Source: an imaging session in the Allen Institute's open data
# A motor cortex neuron that is excited by the spout it moves

A mouse earned water by making one neuron in its motor cortex fire. The neuron's activity moved a spout towards the mouth, and the mouse succeeded on 69 of 82 trials. This looks like a cell issuing a command and a machine obeying.

In this session the influence also ran the other way. The spout's first step was usually set off by a flicker of measurement noise on top of a slight rise in activity. Within about a third of a second of a step, the controlling neuron and several other cells were responding, and that response drove further steps. Cortex, machine and mouse appear to have formed a positive feedback loop, which delivered water from the start and did not improve during the session. Other cells in the same patch of cortex responded differently to two stopping places of the spout less than a millimetre apart.

## The circuit and the experiment

The cells lay 125 µm below the surface of primary motor cortex, in upper layer 2/3, in a four-month-old male mouse bred to express the calcium indicator GCaMP6s in excitatory neurons. Motor cortex listens as well as commands: in its whisker region, single pyramidal cells receive input from both somatosensory cortex and thalamus (Goz and Hooks, 2023).

Twenty-six cells chosen by the experimenter were imaged 19 times a second, for about four minutes at rest and then 15 minutes in the task. Activity is given as the percentage rise in fluorescence above baseline (ΔF/F), uncorrected for light from the surrounding tissue. Shaded bands in the figures are standard errors.

One cell, the conditioned neuron, controlled the spout. Each trial began with the spout retreating, followed 0.18 s later by a tone. Whenever the cell's fluorescence passed a trigger level, the spout advanced in steps of 0.68 mm, faster for brighter signals. Nine steps within ten seconds made water available at the next lick. In the published version of this task, a pole on the spout lets the whiskers feel its approach. Mice there typically improve within 40 trials, while the conditioned neuron's activity roughly doubles (Daie and colleagues, 2026, preprint).

This session had one addition. Every trial, rewarded or not, ended with 1 to 2.7 s of blue light, during which the cells could not be seen. The mouse had been injected with a virus that the records do not name, so the light's purpose is unknown.

## A step of the spout excites the neuron that caused it

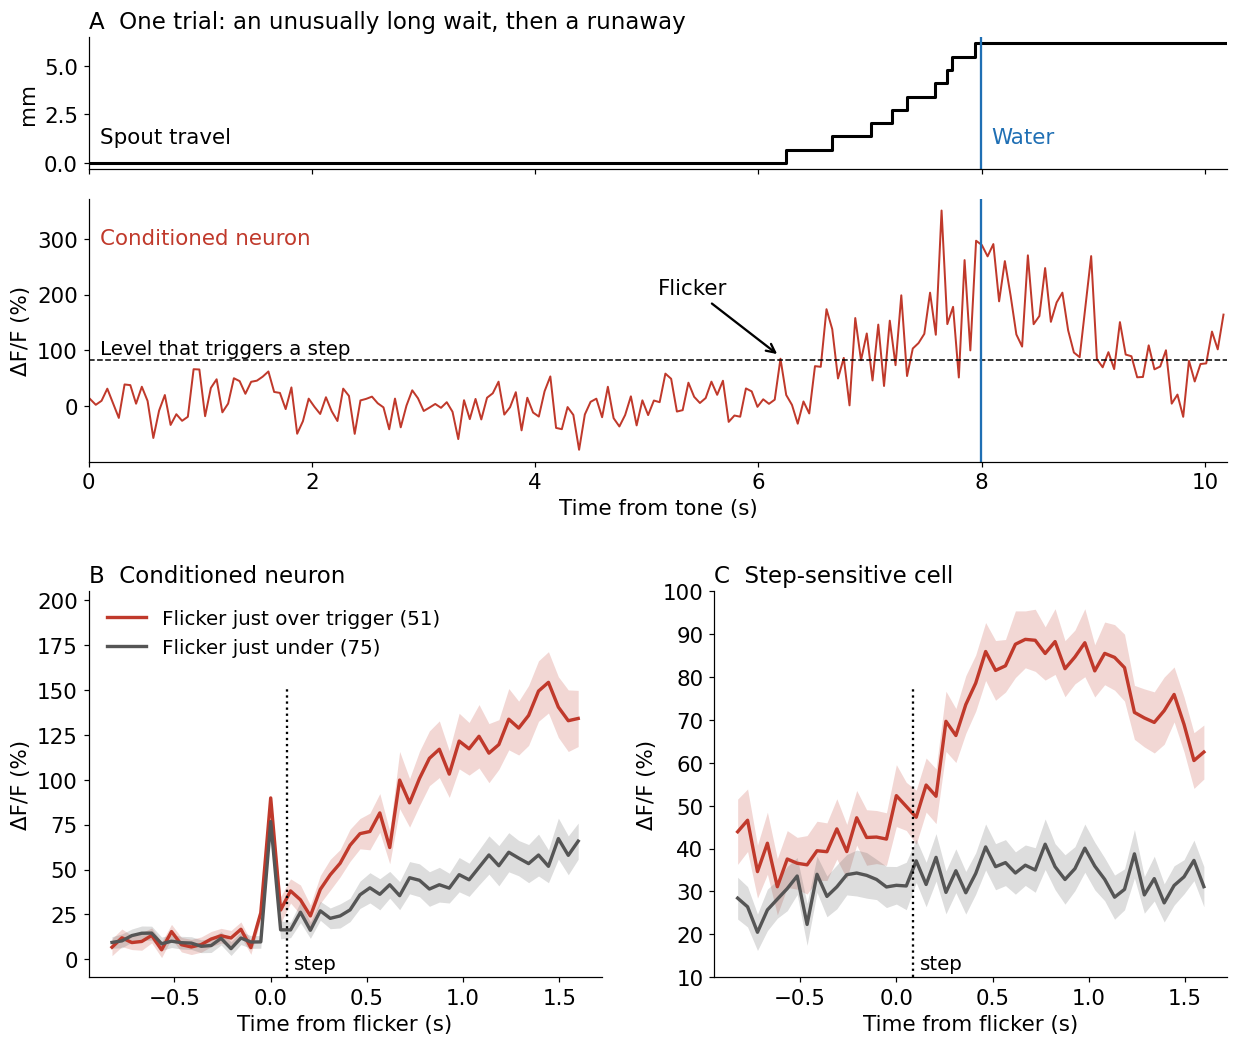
The conditioned neuron typically stayed low for about a second after the tone, sometimes much longer (panel A), and then rose in one accelerating burst. On rewarded trials, the median gap between steps shrank from 0.48 s for the first pair to 0.10 s for the last. The whole run took a median of 1.7 s.

The start of the run was surprisingly slight. In 51 of the 62 trials where the trigger for the first step could be identified, it was a single image frame above the trigger level. Real calcium signals in this cell took over a second to decay, so a 50 ms flicker must be largely noise. Such flickers were not shared by the other cells. The neuron did play a part: the frames on either side averaged 20%, against 4% while waiting, so a little real activity often helped the noise over the line.

This noise supplies a natural experiment. While the spout was paused, flickers that just cleared the trigger and flickers that just missed it were similar in size, averaging 90% and 77%, and arose from nearly the same background. Yet the spout stepped after 46 of the 51 that cleared it, about 0.1 s later, and as promptly after only 18 of the 75 that missed.

The neuron's future depended on which side the flicker fell (panel B). Half a second to a second later, by when further steps had usually followed, its activity averaged 95% after the first kind and 41% after the second. The difference was 54 percentage points, with a 95% confidence interval of 31 to 76. The spout reached the reward position within three seconds in 69% of the first cases and 29% of the second.

Other cells responded too. A step-sensitive cell with no control over the spout gained 39 points (panel C), and two others gained about as much. Two more showed weaker responses. After an isolated step, the step-sensitive cell was halfway to its peak in about 0.25 s and the conditioned neuron in about 0.35 s. The remaining 20 cells changed by a median of less than one point, which argues against a general brightening of the tissue.

The larger flickers probably did contain a little more real firing, since the two traces differ slightly before the step. Allowing for flicker size and the preceding activity reduced the effect to about 30–40 points, significant over a wide range of flickers but not among the closest matches alone. However, no such jump appeared at three lower levels that meant nothing to the machine. At rest, similar flickers were followed by only 21% activity. The loop could also stall: nine of the 13 missed trials ended after two to seven steps.

The likely mechanism is that the mouse feels or hears each step, and that this input excites the neuron either directly or through the movement it provokes. The second route is quite plausible. The brain shifted by about 0.5 µm after flickers that cleared the trigger, against 0.15 µm after near misses, so the mouse was reacting physically. Over the session, brain displacement shared about 30% of this neuron's variance, more than for any other cell. A shift that small is very unlikely to produce a slowly decaying tripling of fluorescence, but it does mean that sensation and reaction cannot be separated here. The flickers test only the start of a run, and its fast finish may also reflect the mouse getting ready to lick.

## Some cells answer the spout's retreat before the tone sounds

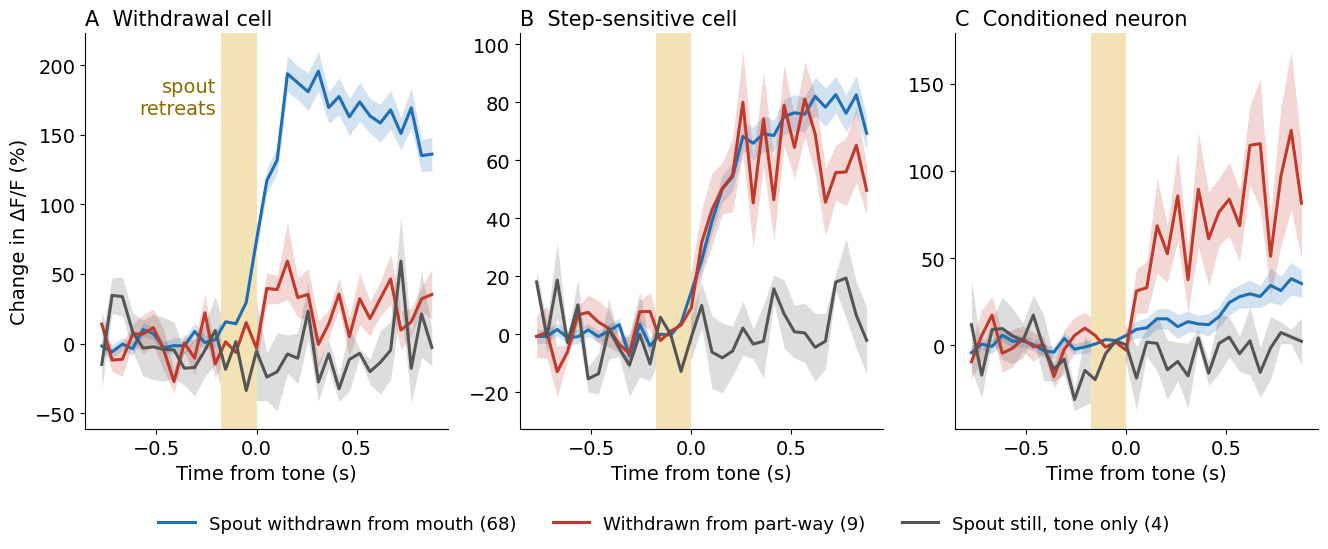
The retreat of the spout gives an independent test, because the neuron did not cause it. Depending on the previous trial, the spout withdrew from the mouth (68 trials), withdrew from part-way (9), or was already home and stayed still (4). The tone was the same each time.

Two cells that seemed to answer the tone actually began rising about 0.05 s before it, while the spout was moving back. The stronger, a withdrawal cell, rose by 152 points when the spout left the mouth and by 38 when it left from part-way. It did not rise to the tone alone. Even among retreats that followed a reward, it responded about half as much again when the spout had stopped closer to the mouth. The step-sensitive cell began rising at about the moment of the tone, by 44 points for either retreat and hardly at all for the tone alone. One cell thus cared where the spout had been, while the other seemed simply to register that it moved.

The conditioned neuron rose by 41 points when the spout retreated from part-way and not at all for the tone alone (p = 0.01). This happened within a quarter of a second after the tone, too early for its own steps to have contributed much. Movement of the spout may therefore excite the neuron even when the water is going away. But the four tone-only trials fell during lapses in performance, so an attentive mouse's response to the tone could also explain this difference.

One result does not fit a simple motion detector. The longest retreat, from the mouth, raised the conditioned neuron by only 11 points. A guess is that the cell is inhibited in the aftermath of drinking, or that it reflects an eager reaction that a just-rewarded mouse does not make.

## The neuron did not get better at the task

The mouse, whose earlier training is unknown, succeeded on eight of its first ten trials. It had also earned three rewards in a brief false start two minutes earlier. Over the first 40 trials, where learning is usually seen, the conditioned neuron's activity in the second before reward showed no trend (rank correlation 0.02).

Later the runs slowed. From the first half of the session to the second, the median duration of rewarded trials grew from 2.75 to 3.79 s. Their number fell from 37 of 41 to 32 of 41, a change within chance. The neuron's signal around reward fell from 231% to 190%, but about half of that fall reflected a dimming of its baseline, and the remainder was not significant. The boost that followed a noise-triggered step was present in both halves.

One reading is that a neuron already excited by the spout leaves little to learn. The slowing has several possible causes. The mouse may have grown less thirsty. The cell's baseline brightness sagged by up to 13% while the trigger stayed fixed, which should make igniting flickers rarer. All four trials without a single step fell in that dimmest stretch. Finally, the blue light may have been meant to interfere with learning. With no light-free trials for comparison, the lack of improvement cannot be attributed to it.

## One extra step switches on a different cell

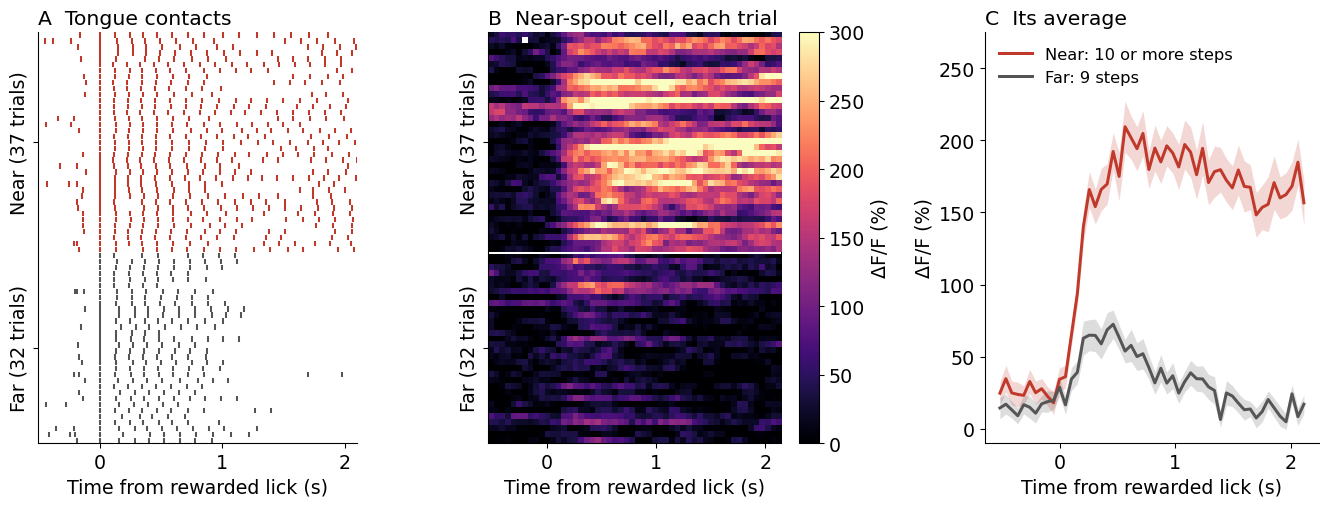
The spout could keep stepping until the rewarded lick, so it did not always stop in the same place. It stopped after nine steps on 32 rewarded trials. On the other 37, when the lick tended to come a little later, it took at least one more step and ended 0.7 to 0.8 mm nearer the mouth. The water delivered was the same.

One cell separated these cases sharply. Early in drinking it averaged 178% with the spout near and 51% with the spout far. The difference appeared about 0.15 s after the rewarded lick. This cell alone identified the spout's position on 61 of 69 held-out trials. The conditioned neuron did not distinguish them over the same interval (168% and 163%).

Neither the timing nor the amount of licking explains the early difference. The tongue touched the spout 6.9 and 6.7 times in the first 0.8 s, and brain displacement was alike in the two cases. Contacts diverged only later, continuing at the near spout and mostly ceasing at the far one (panel A). Even on 15 near trials with no tongue contact in the three seconds before the next tone, the cell was still at 184%.

Two other cells carried the distinction later. One rose after a delay of more than a second, to 66% for the near spout and 7% for the far one. Another preferred the far spout, reaching 359% between trials against 184%.

A reasonable guess is that the near spout touches the lip or whiskers, or calls for a different posture of jaw and forelimb. Whichever it is, a response that looks like an unreliable reward signal turns out to follow, fairly reliably, a sub-millimetre difference in the spout's position or the mouse's adjustment to it.

## Cells take turns, and the conditioned neuron has a partner

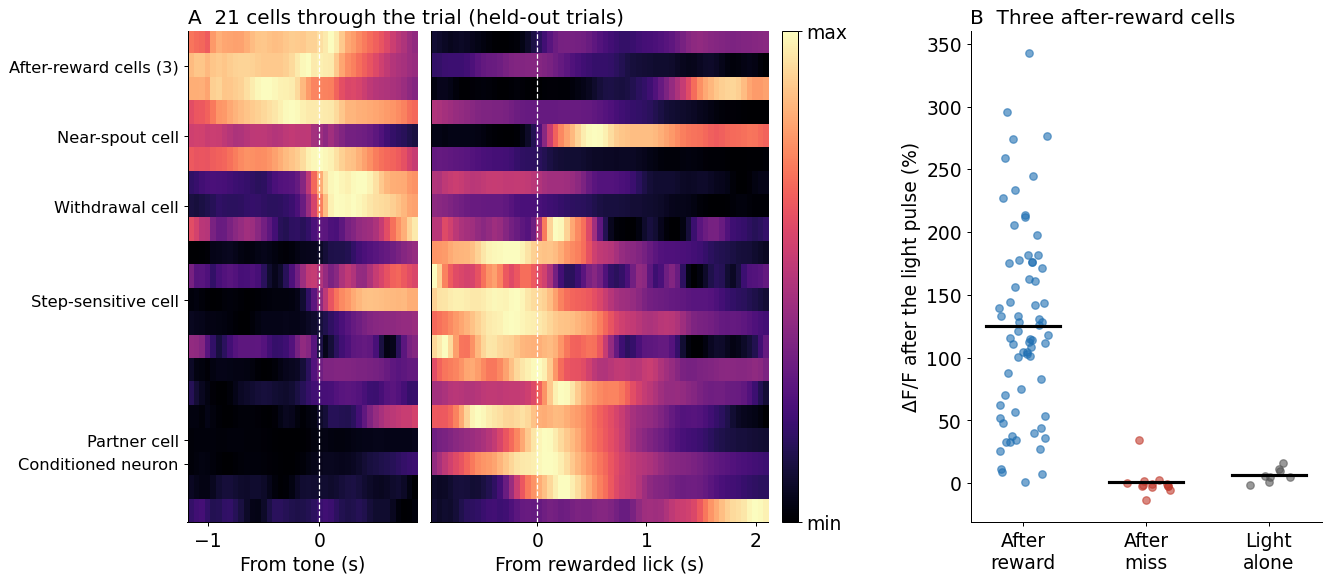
Twenty-one of the 26 cells were tied to trial events more strongly than time-shifted copies of their own activity (p < 0.01). Their order of peaking was similar in odd and even trials (rank correlation 0.73; panel A). Five peaked between trials or as the next trial began, and two peaked just after the spout withdrew. Seven peaked in the last second of the approach and four within about 0.3 s after the rewarded lick. Two peaked later in drinking, and one weak cell had no stable peak. Because the cells were hand-picked, these shares probably overstate task involvement in the layer as a whole.

The conditioned neuron was not alone in its burst. A partner cell, one of those excited by single steps, rose with it and more than doubled its fluorescence on all 69 rewarded trials. The partner was the more consistent of the two. Its peak varied by 18% of the mean from trial to trial, against 29% for the cell that actually earned the water.

The pair had a correlation of 0.74 in the task but 0.03 at rest. The partner stayed quiet through all 11 of the conditioned neuron's resting events, so the two are not one cell seen twice, and the conditioned neuron alone is not enough to drive it. They probably share an input that switches on as the spout approaches. Likewise, much of the sequence may be imposed by the chain of retreat, approach, contact and drinking, without the local circuit having to generate it.

## Activity before a trial reflects the last one

Three cells were most active in the second or so before the tone, where preparatory activity would be expected. But they fired almost only if the previous trial had been rewarded (panel B). About five seconds after a reward they averaged 125%. At the same point before the tone following a miss, they averaged 1%. Sixty of the 68 after-reward values exceeded the highest of the 13 after-miss values.

This activity came just after the blue light, but the light is not sufficient to cause it. Misses received the light too, and eight pulses given before the task were followed by only 6%. The activity also persisted when tongue contacts had stopped for seconds.

Once the previous outcome and the time in the session were allowed for, none of the three reliably predicted how fast the next trial would go (correlations of −0.16 to −0.20 with duration). The sign does match the published study, where stronger pre-trial activity across many cells preceded shorter trials. These cells might hold a trace of the outcome. They might equally follow swallowing, mouth movements or the presence of the spout, which stayed at the mouth only after rewards.

## Rest says little about which cells the task recruits

At rest these neurons were sparsely active. Counting distinct peaks above 80% as events, the median cell produced 1.0 event a minute and spent under 1% of its time above that level. In the task it produced 3.9 a minute and spent 11% of its time there. Twenty-three of the 26 cells became more active, although typically only three were active at once. The conditioned neuron went from 2.7 to 7.3 events a minute, and its median event grew from 158% to 238%.

Among these cells, resting activity said almost nothing about which the task would recruit (rank correlation of event rates 0.10). The step-sensitive cell had no events at rest and 79 in the task.

The most unusual cell did the opposite. It was active for 80% of the rest period, far more than any other, but for only 2% of the time in rewarded trials. The light is unlikely to explain this, since the cell remained just as active between the pulses given before the task. It came back when the task stalled. Twice the mouse went two trials in a row without moving the spout, and on the second trial of each pair this cell flared, once to about eight times its baseline brightness.

Deeper in motor cortex, some neurons are known to fire during quiet wakefulness and to be suppressed during movement (Schiemann and colleagues, 2015). This cell may be an upper-layer counterpart that marks stillness or disengagement, though its return rests mainly on two lapses.

## What this says about the system

In this one mouse, several of the sampled cells of upper motor cortex were closely bound to a nearby object, or to the mouse's reactions to it: whether it moved, where it had moved from and where it stopped. When one such cell was wired to move that object, its responsiveness became part of the control system. The mouse may still have contributed by staying alert, raising the neuron slightly and reacting to each step. But a high success rate did not require that the neuron start each run with a full burst. Replaying the spout's steps with the neuron disconnected, while watching the face and paws, would show how much of the burst the spout alone can evoke.

